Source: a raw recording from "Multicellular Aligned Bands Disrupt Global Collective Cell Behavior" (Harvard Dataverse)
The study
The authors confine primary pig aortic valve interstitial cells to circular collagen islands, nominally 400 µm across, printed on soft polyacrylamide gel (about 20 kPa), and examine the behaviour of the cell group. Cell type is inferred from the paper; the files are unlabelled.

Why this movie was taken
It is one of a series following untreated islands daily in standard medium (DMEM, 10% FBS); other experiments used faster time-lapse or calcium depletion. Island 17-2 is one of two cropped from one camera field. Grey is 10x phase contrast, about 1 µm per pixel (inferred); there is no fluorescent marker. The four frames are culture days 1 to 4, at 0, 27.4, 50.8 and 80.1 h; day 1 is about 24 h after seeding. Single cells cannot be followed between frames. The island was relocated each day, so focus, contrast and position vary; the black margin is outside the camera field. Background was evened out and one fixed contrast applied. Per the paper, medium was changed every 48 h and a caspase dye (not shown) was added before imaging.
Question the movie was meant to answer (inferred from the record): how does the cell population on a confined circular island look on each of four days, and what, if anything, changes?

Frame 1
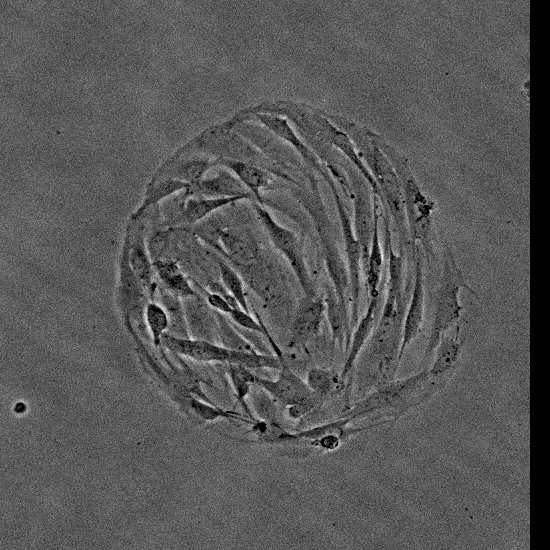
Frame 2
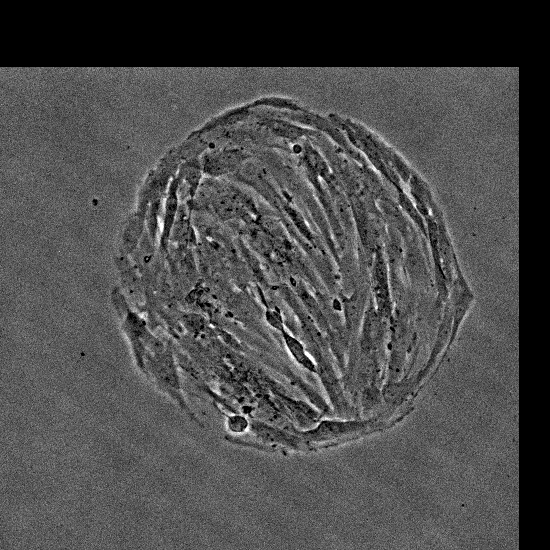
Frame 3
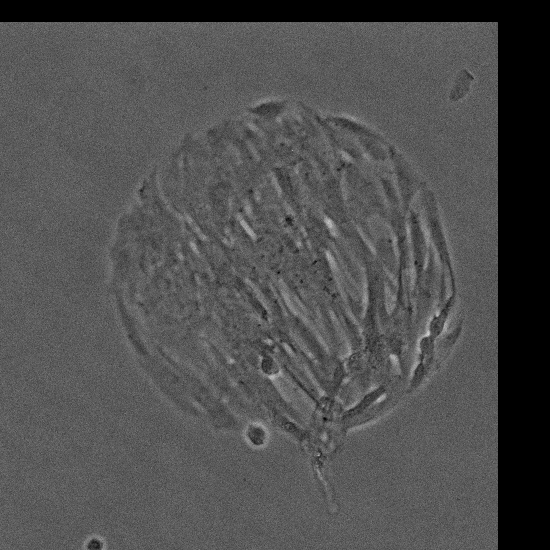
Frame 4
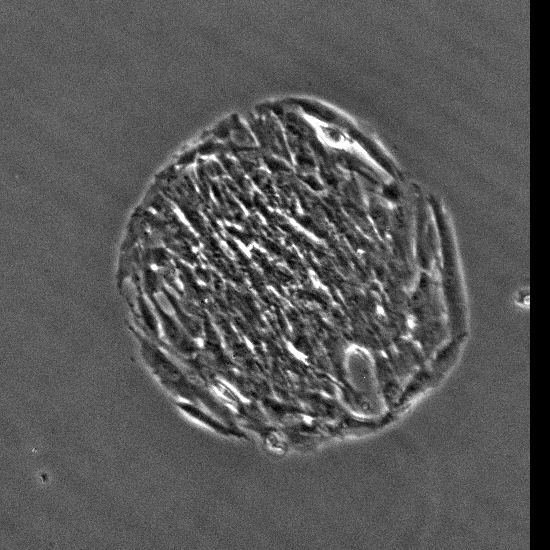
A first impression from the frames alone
The protruding knot disappears, the rim closes, and a smooth oval appears just inside it. Frames show: knot and strand at 53 h are absent at 80 h, when the rim is nearly continuous and a sharply outlined smooth oval lies a short way inward. The oval's long axis looks steeper than the surrounding diagonal spindles, closer to the former fan direction. Inference: the oval may be the scar left by a lost or retracted cell cluster, with the rim bridging before the interior fills. It could also be an opening tear, a very flat cell or a fluid-filled blister under the sheet.

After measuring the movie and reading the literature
A knot vanishes; a sheet gap appears nearby
In one of four islands of what are probably heart-valve cells, a clump sticking out of the edge on day 3 was gone on day 4, and a smooth oval was seen beside its old position; the oval is most likely an ordinary gap in the cell sheet, partly covered by a cell, and nothing shows that the clump caused it.

The causal question cannot be answered here: nothing was imaged between 51 and 80 h and there is no stain. What follows concerns one knot and one oval in one of four islands.

Seen. On day 3 spindles fan towards the lower edge and meet a granular knot with a strand reaching 1.34 island radii. On day 4 both are gone, the edge is continuous at the site, and a sharp oval about 73 x 39 px lies nearby. The edge was already continuous on day 2, so "closes" means restored.

What the oval is (inferred). Its upper part is smoother than all 400 sampled sheet patches and near bare gel (SD 11.6, gel 9.2, sheet 41.6). Its bright edge (1.58x gel) round a near-gel core (0.91x) has the same sign as four control gaps in 27-1 and 8-2 (edges 1.14-1.46x). I read it as a gap or strong thinning. Against this, the core is darker than the measurable 8-2 gap cores (0.98-1.03x), the upper part is only 0.84x gel, and the lower lobe contains a dark wedge and a ring at 1.76x gel noise, so it is not empty. A very flat cell remains possible at about 25%, and a blister is not excluded.

Is it the knot's scar? Not shown. The oval's centroid is 54 px from the knot and 38 px from the fan's convergence point, 20 degrees round the rim; its nearest edge is 11 px from that point. Random placement is as close in 4-9% of cases, which favours some spatial link, but the test was chosen after the fact and the shared corner geometry would explain it as well. The steep axis (82 degrees) matches the local day-3 texture (81), though that texture is weakly ordered (coherence 0.26). A smooth patch already lay there on day 3 by eye; the measurement is inconclusive, while days 1 and 2 do show low texture.

Replicates: 3 of 3 other islands show smooth interior gaps at some time, and 0 of 3 a protruding knot that is lost. A knot is thus not needed for a gap.

Processing: no projection or averaging over time is involved, but background division can darken bare gel (0.70-0.91x in 27-1), and contrast rose from SD 19 to 49 between frames 3 and 4. This could exaggerate the outline or hide an earlier gap; it could not invent one oval or remove the strand. Cropping does not cut the site. One hot pixel was excluded.

The source paper could not be read. Nearest opened work is PMC13469578 on spontaneous holes near alignment defects. Only the single knot-gap coincidence is left as new.

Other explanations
1. A very flat cell filling the oval (about 25%): for, core darker than gel and the ring-like body in the lower lobe; against, two flat-cell spots in 27-1 have about 2x gel noise. Not decisive: flat-looking sheet in 8-2 has only 1.2-1.3x.
2. Fluid blister (about 7%): for, smooth sharp outline; against, no overlying cell texture. A single focal plane cannot exclude it.
3. Scar of the lost knot (a sub-case of the gap; 15-20%): for, nearest edge 11 px from the fan convergence, closer than chance in 4-9% of placements, and steep axis; against, centroid 38-54 px away and 20 deg round the rim, a smooth patch probably there already, and gaps in 3 of 3 islands with no protruding knot.
4. Optical artefact alone (about 3%): see full report; it can exaggerate the outline, not create one oval.

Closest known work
Nearest opened: PMC13469578, a model of spontaneous holes in cell monolayers that also summarises MDCK experiments (Sonam et al.) in which holes open on soft polyacrylamide near alignment defects. Same: holes in an aligned layer on soft gel. Different: epithelial, simulated, no circular island, no protruding knot. What is left as new: only the coincidence of one lost knot with one nearby gap in a probable valve-cell island.
PMC7614076 (Sonam et al.): could not be opened.
PMC10778193 (passages): cites contraction of valve-cell layers released on aggregation; no oval gap in passages read.
PMC4799373 (passages): fibroblasts move tangentially along a cut gap before filling it, in 3D microtissue; resembles 'rim bridges first'.
PMC3482191 (passages): pig valve cells form nodules from day 4; no gap in passages read.
PMC10019763, PMC12262410: not opened, leads only.

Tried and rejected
Flood-fill of the oval leaked to the background; a hand outline was used. Automatic smooth-patch counts in other movies nearly missed the visible 8-2 day-4 gaps, so are not used. First circle fit had residuals up to 9 px; replaced by a mask fit, 3.4-4.2 px. An earlier hand estimate of the oval centre gave 59 and 42 px to knot and convergence point; the outline centroid gives 54 and 38 px. The flat-cell discs in a check are cell interiors, not whole cells, so they do not test edge polarity for a flat cell. Rotation as the cause of the offset is unlikely (a rounded rim body, if the same, shifted 4 deg) but no fixed debris proves it.

